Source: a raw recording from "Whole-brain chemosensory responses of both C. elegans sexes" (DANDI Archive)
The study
The authors hold adult C. elegans hermaphrodites and males in the U-shaped trap of a microfluidic chip and flow food, pheromone, odour, salt, osmotic and toxic cues past the nose in random order, each for 15 s followed by 45 s of buffer, to compare chemosensory responses across the brain between the sexes.

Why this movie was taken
It is one recording of many in that collection, an excerpt around the first presentation of 450 mM NaCl (high salt) to one adult male of the NeuroPAL strain with GCaMP6s in all neuronal nuclei. Left panel: whole field, head on the left (nose up), tail on the right, mid-body out of view; green is GCaMP6s (brighter means more calcium), magenta a calcium-insensitive red marker of neuronal nuclei. Small specks along the body can be gut autofluorescence. Right panel: the same head enlarged 2x, GCaMP6s alone in gray. The clip runs 0 to 59.77 s in 160 frames, about 0.38 s apart; salt is delivered from 15.4 to 30.5 s, with buffer before and after. Pixels are 0.4 µm (left panel). Each frame is a maximum projection of 23 smoothed planes, so nuclei at different depths can overlap. Contrast is fixed; motion and bleaching are not corrected, and the picture may be rotated or mirrored.

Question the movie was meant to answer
Does calcium in neuronal nuclei of the head or tail change around the high-salt delivery, and if so where, when and in which direction?

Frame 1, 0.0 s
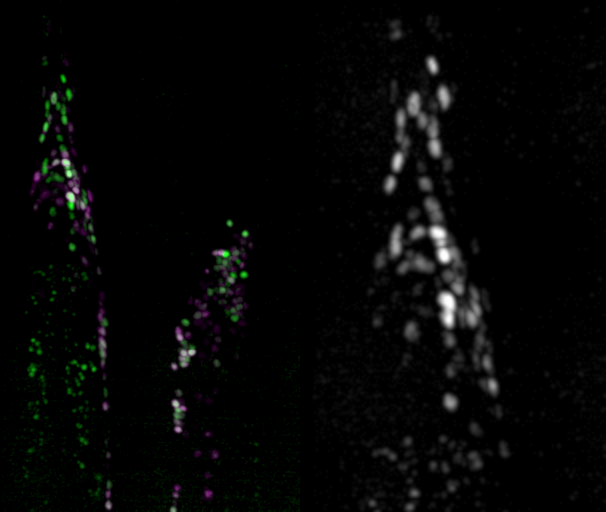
The nervous system of an adult male worm is in view at its two ends. In the head, sensory neurons, interneurons and motor neurons crowd into ganglia around the nerve ring, and other nuclei line the tapering snout. The tail holds a second dense cluster, which in males is enlarged by the ray, hook and spicule neurons used in mating. Strings of nuclei running along the body are probably ventral cord motor neurons. Specks behind the head with GCaMP-channel signal but little red marker are probably gut granules.

Amphid sensory neurons open to the outside at the nose. In other work, ASEL responds to rising salt and ASER to falling salt, while ASH responds to noxious osmotic strength, feeding circuits for steering and withdrawal. A 450 mM NaCl pulse could engage both taste and osmotic avoidance. Nuclear GCaMP6s follows cytosolic calcium with a lag and smoothing, so responses should look like slow rises or falls rather than spikes.

The animal is now in buffer, about 15 s before salt. A few nuclei in the head ganglia already shine strongly beside many dim ones, and several tail nuclei are bright. One frame cannot separate high resting calcium from strong reporter expression or overlapping nuclei, so this is the baseline for comparison.

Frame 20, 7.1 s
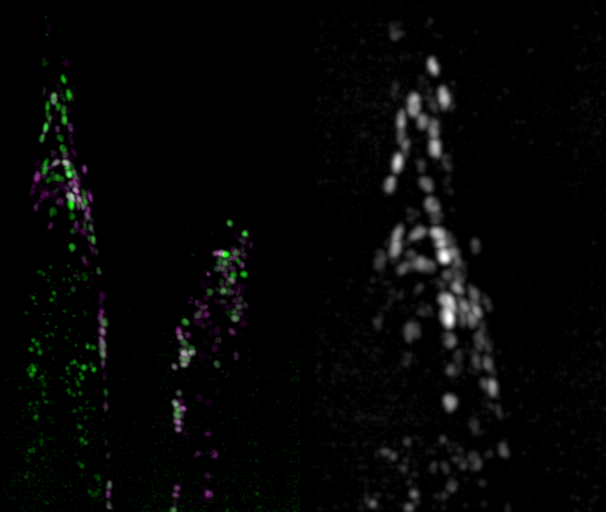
Activity is already shifting in a group of neurons while the worm is still in buffer, so these changes cannot be a response to the coming salt. The anterior nucleus of the bright pair beside the nerve ring loses about 40% of its GCaMP signal over the 7 s and the anterior nucleus of the pair just behind it about 30%, while their posterior partners stay bright. A dimmer neuron on the flank beside the second pair falls by about a third in step with them. In the tail, a column of nuclei that is probably posterior ventral cord falls too, so the change spans both ends of the body.

The red marker fades in most of the same nuclei, by at least as large a fraction where it is not at the display limit. A calcium-insensitive marker should not do that unless nuclei move in depth or it picks up calcium-dependent light. The snout nuclei and most other marked nuclei hold nearly steady, which argues against bleaching or a shift of the whole head, but GCaMP brightness alone cannot be read as calcium here. An isolated nucleus at the outer edge of the head brightens, again in both signals.

If the changes are neural, spontaneous network activity, common in immobilised worms in other work, or slow decay after an earlier cue is likely.

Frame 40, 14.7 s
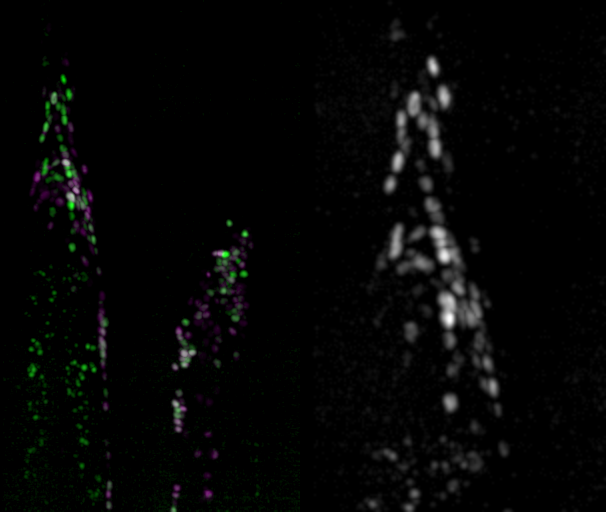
The head network does not settle before salt; it reaches a low point and turns upward on its own. The anterior nuclei of the two bright pairs and the flank neuron that fell with them are dimmest at about 12 s, then start to brighten together. By 14.7 s the cell beside the ring has regained roughly a fifth of its signal at the low and the one behind it somewhat less. The column of nuclei leading into the tail turns up at the same time. Because salt has not yet been switched on, the start of this rise must come from spontaneous activity or a depth movement, not from salt.

The red marker dips and recovers in these same nuclei, so the cause is still open. The posterior cell of the ring pair dims modestly, while that of the pair behind it stays bright.

A neuron crossing the ring beside the anterior bright cell fades to about half its starting GCaMP signal, entirely in buffer. The isolated nucleus at the outer edge of the head stays bright until about 11 s and then fades in both signals.

Salt is due in under a second, so the baseline is already rising. A convincing salt response should start after 15.4 s in a neuron that was steady before.

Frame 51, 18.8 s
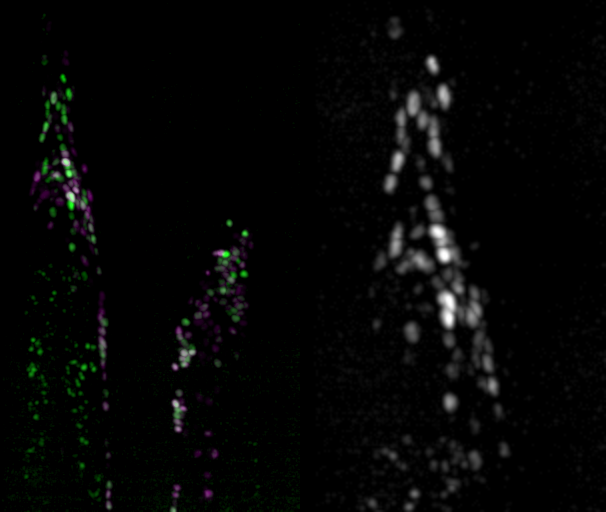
A neuron in the middle of the ring switches on about a second after salt arrives, and it is the best candidate for a salt response. It was steady before salt. Between 15.8 and 18.0 s its red marker climbs about eightfold and its GCaMP signal by more than half, while most neighbouring nuclei keep their shape and brightness, so movement is an unlikely cause. A marker that steps with the cue is not behaving as calcium-insensitive. In other animals of this collection, too, it steps at cue onset or removal, so it probably carries calcium-dependent light, or the two signals are exchanged. Amphid sensory neurons or interneurons directly below them could respond this fast, but position cannot name the cell.

The anterior nuclei of both bright pairs and the flank neuron that follows them also brighten, passing half of their rise near 16 s. They only continue a rise that began at about 12 to 13 s, so salt cannot have started it, although it could have strengthened it. The posterior cell of the ring pair recovers as well.

The column of nuclei leading into the tail brightens with these head neurons. That suggests a body-wide state, perhaps a motor command reaching cord motor neurons, rather than a response confined to the head.

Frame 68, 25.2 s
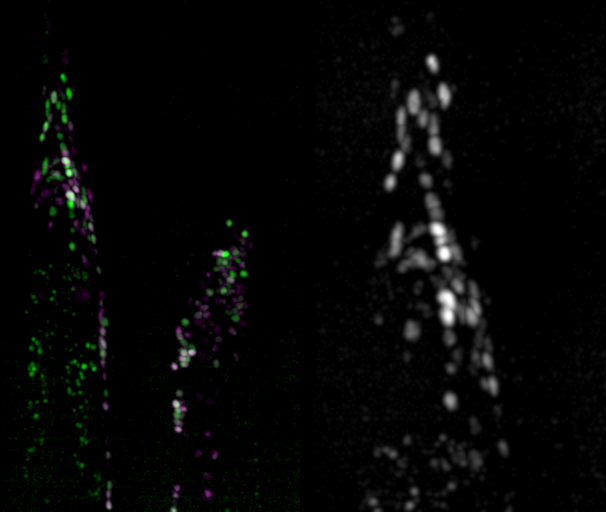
Two kinds of activity now separate. The mid-ring neuron that switched on at salt onset peaks near 19.5 s and is already decaying while salt still bathes the nose. By 25.2 s its red marker has lost about two fifths of its peak and its GCaMP signal has slipped part of the way back. That is the time course of an adapting onset response.

The anterior nuclei of both bright pairs instead reach a plateau, with a slight further rise in the one beside the ring. Their posterior partners stay bright and the flank neuron stays high with them. These nuclei are close to the top of the display range. The plateau fits a persistent interneuron state, and because it began to build before salt, tonic salt input is not needed to explain it.

A neuron on the flank between the two pairs, steady until salt onset, becomes dimmer: its marker and GCaMP signals have both fallen to about half by 25.2 s. It did not follow the earlier swing of the bright pairs, so it is a candidate for a neuron that salt suppresses.

The snout nuclei change little in GCaMP. The column leading into the tail stays high, in step with the anterior head neurons.

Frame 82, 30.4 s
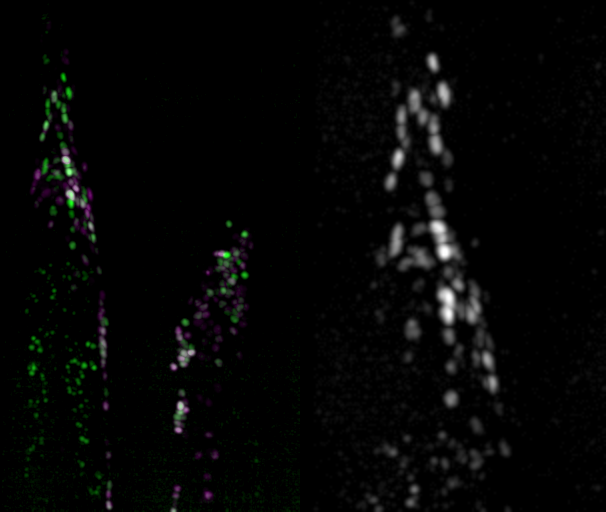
The anterior nuclei of both bright pairs, beside and just behind the nerve ring, keep their high state to the end of the salt pulse. From 25.2 to 30.4 s they remain close to their plateau and lose only several percent at the end. Their posterior partners stay bright, and the flank neuron and the column leading into the tail remain high with them. Such a long plateau suggests a persistent network state, which salt may be helping to maintain but did not start.

The mid-ring onset neuron continues to fade and its GCaMP signal is back near its pre-salt level, so its response adapts during the pulse. The flank neuron between the two pairs stays low, as expected if salt suppresses it.

One more neuron joins late. A cell on the posterior flank, well behind the second bright pair, rises by about a third in GCaMP between 28 and 30.4 s, and its marker rises too. It starts before buffer returns, so it is not an off response.

The snout nuclei change little in GCaMP. Buffer returns just after this frame, a step that could recruit neurons tuned to falling salt, such as ASER.

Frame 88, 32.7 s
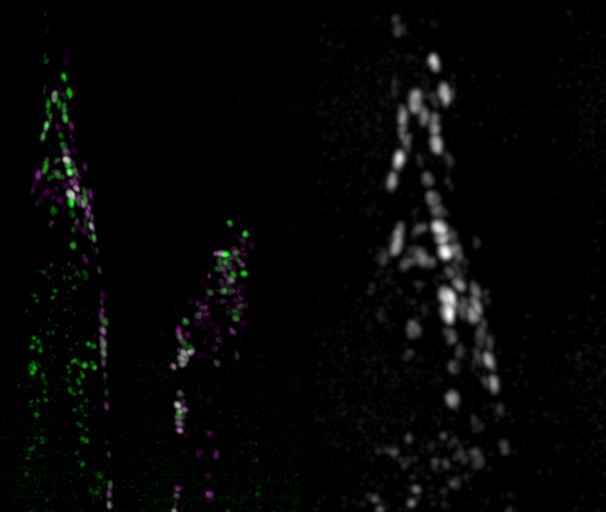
The high state of the anterior head neurons starts to break down about when buffer returns. By 32.7 s the cells beside and just behind the nerve ring have each lost roughly a seventh of their GCaMP signal, and the flank neuron that follows them has dropped by a similar share. The posterior ring cell softens a little. The column leading into the tail falls at the same time, so this is again a change of state seen at both ends of the worm.

The timing fits withdrawal of salt drive, but the fall begins within a second or so of the switch, before salt need have washed fully from the nose and nuclear signal relaxed. The same neurons also fell in buffer without any cue, so a spontaneous end to the state is at least as likely.

The posterior flank neuron that joined late stays high, close to its peak. The neuron that dimmed during salt is still low, and no neuron clearly begins to rise at salt removal, so an ASER-like off response is not evident yet. The snout nuclei change little in GCaMP.

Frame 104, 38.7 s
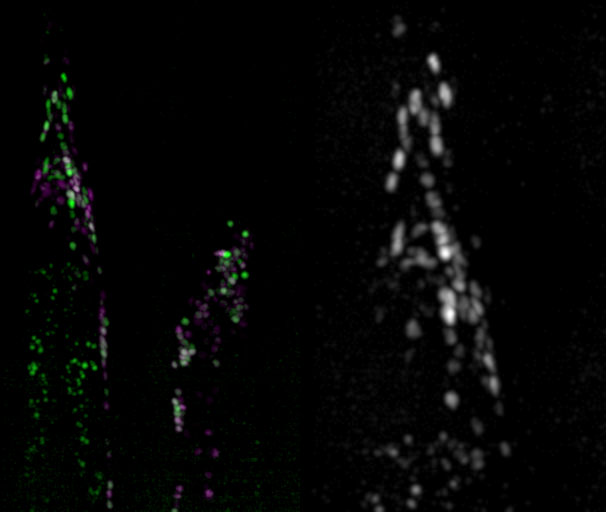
Several neurons come on after salt removal while the anterior bright neurons decline. The flank neuron that dimmed during salt starts to recover at about 34 to 35 s and more than doubles by 38.7 s, in both the red marker and GCaMP, passing its pre-salt level in the marker. From about 36 s, a cell behind the ring and a ring-shaped nucleus on the opposite flank also appear strongly in the marker, with almost no GCaMP signal. Rises this large in nuclei that were flat during salt fit an off response or rebound, perhaps in neurons driven by falling salt as ASER is in other work [PMC6333676], but a start 4 to 6 s after the switch could also be a secondary network effect.

The anterior neurons of both bright pairs lose about a quarter to a third of their remaining signal and are clearly dimmer. They pass half of their fall within a second of each other, at 33.5 to 34.2 s, so no firm order can be read. Their posterior partners stay bright, with a modest dip in the ring cell.

The column leading into the tail falls with them. Because the same group fell in buffer at the start, about 30 s after any earlier cue, shared spontaneous activity remains a strong alternative to loss of salt drive.

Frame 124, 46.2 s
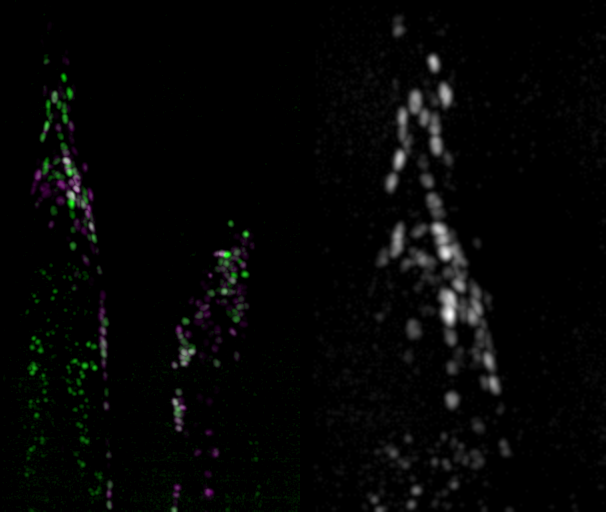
The neurons that came on after salt removal reach their peak. The flank cell that had dimmed in salt is highest at about 41 to 44 s, well above its pre-salt level in the red marker. The cell behind the ring reaches its own maximum at about 43 to 45 s, and faint GCaMP signal now appears there too. The ring-shaped nucleus peaks earlier and is already declining. This slow, shared recruitment fits rebound or a new network state after salt, with direct sensory drive by the falling salt less certain.

The anterior neurons of both bright pairs reach a second low near 41 s and then begin to climb, although the worm has been in buffer since 30.5 s. By 46.2 s the cell beside the ring is up by about a third and the one behind it by about a tenth. The flank neuron that follows them and the column leading into the tail also begin to recover. Their posterior partners stay bright, with a slight dip in the ring cell.

A rise that begins about 11 to 12 s after salt removal is too late for a simple off response. Like the rise before salt, it points to slow, shared spontaneous activity in this group, distinct from the neurons that follow the salt steps.

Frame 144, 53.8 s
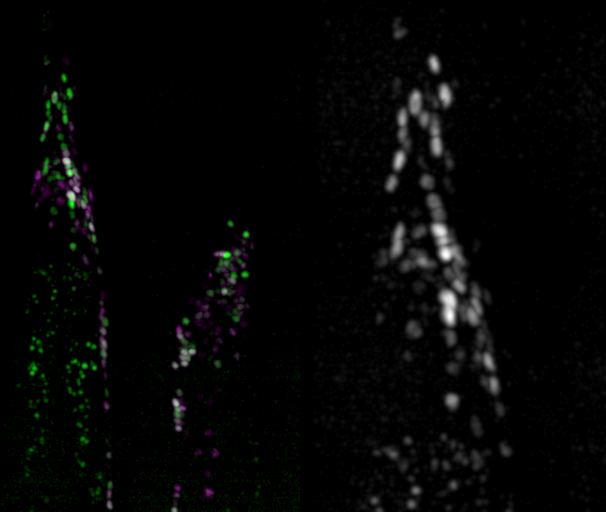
The anterior neurons of both bright pairs complete a second high state entirely in buffer. Most of the climb is over by about 50 s, and by 53.8 s both have levelled off. Their GCaMP signal is about a tenth to a seventh lower than on the plateau during salt, although that first plateau was near the display limit. The flank neuron that follows them and the column leading into the tail rise in step, and the posterior partners stay bright.

A plateau that begins nearly 20 s after salt removal needs no ongoing salt input, so slow, shared network activity is the better explanation for this group. The two lows are about 29 s apart, and so are the midpoints of the two falls. In other work on immobilised worms, AVA command interneurons show sustained spontaneous epochs of high activity [PMC8570696], and cord motor neurons driven by them could explain the matching tail column, but these cells cannot be identified by position alone.

The cell behind the ring that appeared after salt removal now fades by about a third in the red marker, while the flank cell that rebounded stays high. Their paths differ from the recurring group, which supports treating them as a separate response. The snout neurons change little in GCaMP.

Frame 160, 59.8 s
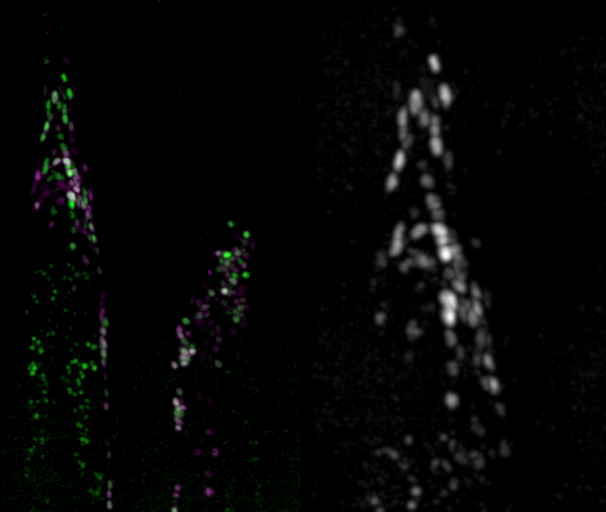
The anterior neurons of both bright pairs stay in their second high state for most of this interval and then begin to slip, losing about a tenth of their peak in the last few seconds, about 29 s after salt left. The flank neuron that follows them and the column leading into the tail also ease. A state that persists and ends in buffer again favours slow, shared network activity over salt input.

A neuron crossing the ring beside the anterior bright cell switches back on after about 56 s: its GCaMP signal doubles and its red marker rises several-fold. A nucleus on the opposite flank brightens with it. Both were also bright in the first seconds of the clip and faded together, so they probably share input, although their lengthened outlines leave movement possible. The posterior flank neuron that had joined late in the salt pulse falls at the same time, and one tail nucleus brightens.

Overall, the large swings of the bright pairs began without salt and recurred in buffer. The changes that best follow salt are elsewhere: a mid-ring neuron that came on at onset, and a flank neuron that dimmed during salt and rebounded after it. They are strongest in the signal listed as the calcium-insensitive marker, so that label needs checking before they are called calcium responses.

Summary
Sensory neurons opening at the worm's nose feed interneurons around the nerve ring, which select movement states; nuclear GCaMP6s reports their calcium with a lag. In this male two patterns overlap. The first is a slow swing in the anterior members of the bright pairs beside and just behind the nerve ring, a flank neuron and a column of nuclei leading into the tail. They fell in buffer to a low near 12 s, turned up before salt arrived at 15.4 s, stayed high through 30.4 s, fell to a second low near 41 s, and rose again in buffer to a plateau by about 50 s. Slow, shared network activity probably explains this best. The second pattern follows salt: a mid-ring neuron came on within about 1 to 3 s of onset and adapted, and a flank neuron dimmed during salt and rebounded from about 34 to 35 s. Snout neurons changed little in GCaMP. The red marker, listed as calcium-insensitive, changed in most of these nuclei, usually by a larger fraction than GCaMP, so the reading as calcium is provisional.

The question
Signals did change around salt delivery, but the most obvious change was not started by salt. The bright pairs and the tail column began rising about 3 s before onset and repeated the rise in buffer. The better salt candidates are in the head: a mid-ring neuron rose between 15.8 and 18.0 s (GCaMP up by more than half, marker about eightfold) and then decayed; a neuron on the flank between the bright pairs fell to about half during salt and more than doubled by 38.7 s; and two further nuclei appeared in the marker from about 36 s. No tail nucleus could be tied to salt. One presentation cannot establish cause, and overlap, saturation and small movements could still hide weaker responses. Cell identities cannot be judged from position here.

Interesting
1. The marker listed as calcium-insensitive behaves like an activity signal. In other animals of the collection it steps at cue onset or removal, once with GCaMP nearly flat, and in four recordings GCaMP typically follows it by only about 6 to 7% of its change. The two signals may be exchanged, with slight leakage between them; depth movement alone should not follow cues so closely. I am fairly confident that it is not calcium-insensitive as shown, less so about the reason. Checking the channel order in the raw volumes would settle it.

2. The two anterior head neurons and the tail column swing together, with lows about 29 s apart. They may share a command-like state that reaches cord motor neurons. I am fairly sure they co-vary, but unsure it is a rhythm, as barely two cycles are visible. Longer buffer-only recordings with NeuroPAL identification would test this.

3. A neuron crossing the ring and one on the opposite flank were bright at the start, faded in buffer before salt, stayed low, and came on together after about 56 s. Salt therefore did not begin their decline. They may be partners with shared input, although their changing outlines leave movement possible. Confidence is low to moderate; tracking both nuclei in three dimensions would separate these.

